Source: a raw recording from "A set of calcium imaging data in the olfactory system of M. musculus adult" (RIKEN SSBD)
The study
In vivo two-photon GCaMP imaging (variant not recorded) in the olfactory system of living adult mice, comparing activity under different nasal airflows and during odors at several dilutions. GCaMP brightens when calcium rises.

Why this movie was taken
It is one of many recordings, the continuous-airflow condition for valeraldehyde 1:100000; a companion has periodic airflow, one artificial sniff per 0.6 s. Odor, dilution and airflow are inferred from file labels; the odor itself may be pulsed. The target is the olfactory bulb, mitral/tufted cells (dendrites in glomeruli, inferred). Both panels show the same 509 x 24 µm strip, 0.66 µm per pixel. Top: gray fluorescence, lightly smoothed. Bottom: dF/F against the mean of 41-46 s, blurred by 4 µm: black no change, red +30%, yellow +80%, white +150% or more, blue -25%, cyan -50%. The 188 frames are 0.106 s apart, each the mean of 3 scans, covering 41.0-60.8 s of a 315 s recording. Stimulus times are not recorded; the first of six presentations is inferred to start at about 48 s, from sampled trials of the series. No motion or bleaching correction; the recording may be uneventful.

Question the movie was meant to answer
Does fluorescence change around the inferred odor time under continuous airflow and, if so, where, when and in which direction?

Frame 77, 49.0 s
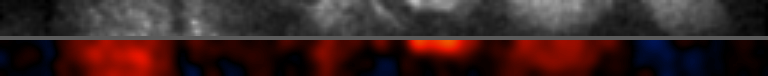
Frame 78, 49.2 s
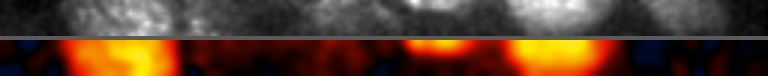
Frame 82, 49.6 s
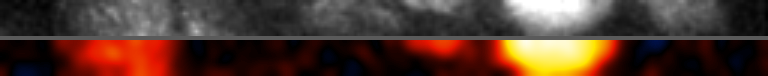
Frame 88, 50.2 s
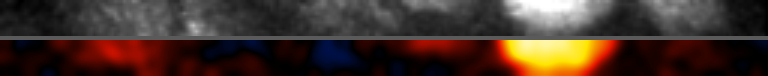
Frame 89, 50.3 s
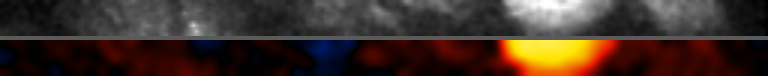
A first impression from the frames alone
Two peaks about 0.6 s apart, shared by two separated glomeruli under continuous airflow, with no third. Seen: both patches peak near 49.3 s at 80-110%, fall to about 30%, peak again near 49.9 s at 60-80%, and reach rest by 50.5 s. Background: the artificial sniff period is 0.6 s in the companion, but there should be no such rhythm here. Inference: common drive is likely because two separated glomeruli do this in step. Candidates are pulsed odor delivery, residual breathing, a valve transient, or bulb-wide inhibitory feedback that cuts the first burst and then releases the cells. The missing third peak fits a short two-pulse stimulus or a damped network rebound better than an ongoing rhythm.

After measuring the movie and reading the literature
Odor response comes in two pulses without sniffing
With air flowing steadily through a mouse's nose, two of three odor-responding brain clusters brightened twice about 0.6 s apart and in step, probably because the odor itself came in two puffs, although the odor level was not recorded.

The cause is untested. The odor level, valve and breathing were not recorded, and only one of six presentations can be seen. What follows separates what is there from what is inferred.

Under steady nasal airflow, 2 of 3 responding glomeruli brighten twice. The left patch peaks at 49.28 and 49.90 s and the edge-cut tuft at 49.29 and 49.90 s, with the signal between falling to less than half of either peak. The dips are 24 and 12.6 times the pre-odor noise, the traces correlate at 0.98 without measurable lag, and a third event fits at zero. The third glomerulus, the brightest, has a plateau at its core and only a weak dip at its rim; none of its 14 blocks passes 5 SD. Gamma, median pixels, clipping, motion and repeated frames do not explain the dip. Averaging three scans could blur it but not plausibly make it.

The companion movie has pulsed airflow with a 0.600 s period. That rhythm stands out in 8 of 9 regions there and in 0 of 9 under continuous flow, before or after the odor. So ongoing airflow is an unlikely source of the spacing. Yet the spacing, 0.61-0.65 s, is close to the machine period. The plainest reading is that the odor itself arrived as two puffs on that clock, at about 70%.

Several results count against this or do not help. The fitted interval is 0.02-0.05 s longer than 0.600 s. The relative size of the second event differs between the two glomeruli and reverses between the movies, so delivery alone does not set the shape. The companion's two odor peaks could come from two sniffs of one longer odor step. Onsets agreeing within 0.1 s between movies show a trigger, not pulsing. The decay test is indecisive: the fractional fall is no faster after the first peak, but in the left patch the absolute fall is slightly faster. The tuft undershoots afterwards. Inhibition with release therefore stays possible, as do on and off responses to one step and a valve transient.

The reader's common drive is supported for two glomeruli, its pulsed-odor candidate is favored, and its rebound candidate is less likely but not excluded. Phase-locking over repeats could not be tested.

The source text was not available. The design resembles Iwata, Kiyonari and Imai 2017, known here only from a citation. The nearest paper opened shows mitral and tufted cells following odor pulsed at 2 and 20 Hz, and continuous airflow did not produce the slow bulb rhythm in rats. On my reading nothing new in biology remains; a concentration trace or the other five presentations would decide.

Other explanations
1. Circuit inhibition cutting the first burst, then release or rebound (about 12%). For: undershoot in the tuft; unequal, glomerulus-specific second peaks; the left patch loses slightly more per frame after peak 1 (21, 45, 48 points) than after peak 2 (24, 41, 27). Against: fractional fall is not faster after peak 1 (0.89, 0.72, 0.59 vs 0.80, 0.58, 0.52), and the match to 0.6 s would be chance. The decay test is not decisive.
2. One odor pulse distorted by a valve or line transient (about 8%). For: shared by separate responders. Not separable from two intended pulses without a detector.
3. On and off responses to a single odor step of about 0.6 s (about 7%). For: shared timing. Against: the second event resembles the first and needs off-excitation in both glomeruli.
4. Residual breathing or airflow modulation of one longer odor (about 2%). Against: no 1.667 Hz signal in 0 of 9 regions; airflow present only during the odor cannot be excluded.
5. Motion, clipping, averaging or chance (<1%). Against; the left patch has 0 peaks of 20% or more outside the odor window, though the noisier tuft has 5.

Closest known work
PMC9145232 (opened at matched passages), the nearest: mouse mitral and tufted cells couple to odor pulsed at 2 and 20 Hz, more than to constant odor. Same: output cells follow odor fluctuations near this rate. Differs: electrophysiology, not glomerular calcium under steady nasal flow. Left as new if my reading is right: nothing beyond one example in another preparation.
PMC8127944 (opened at matched passages): glomerular mitral/tufted GCaMP6f signals measured with plume fluctuations. Differs: natural plumes, no controlled nasal flow.
PMC3027679 (opened at matched passages): in rats, continuous deodorized nasal airflow never induced the slow bulb rhythm. Same as the missing rhythm here outside the odor. Differs: LFP.
PMC12506969 (opened at matched passages): cites Iwata 2017 for odor-induced phase shifts lost without mechanical stimuli.
PMC6597857 (opened at matched passages): artificial inhalation at 0.25 Hz with two-photon imaging. Differs: no steady flow.

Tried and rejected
Residual 1.667 Hz rhythm in the continuous trial: 0 of 9 regions above their 95th percentile, before or after; nearest is the tuft before the odor (1.80 vs 1.96%). The looser 1.6-1.7 Hz band in a check had put the tuft marginally above (2.0 vs 1.9%).
A third peak: fitted at zero in both patches and both movies.
A lag between patches: 0.01-0.03 s, below the frame interval.
Motion: too small.
Decay comparison as proof against inhibition: not decisive, since fractional and absolute falls disagree for the left patch.
Onset agreement between movies as proof of pulsing: withdrawn; it shows only a triggered onset.
Double peak in the spot and gap: 10-15% rise, one detected peak each, too weak to count.

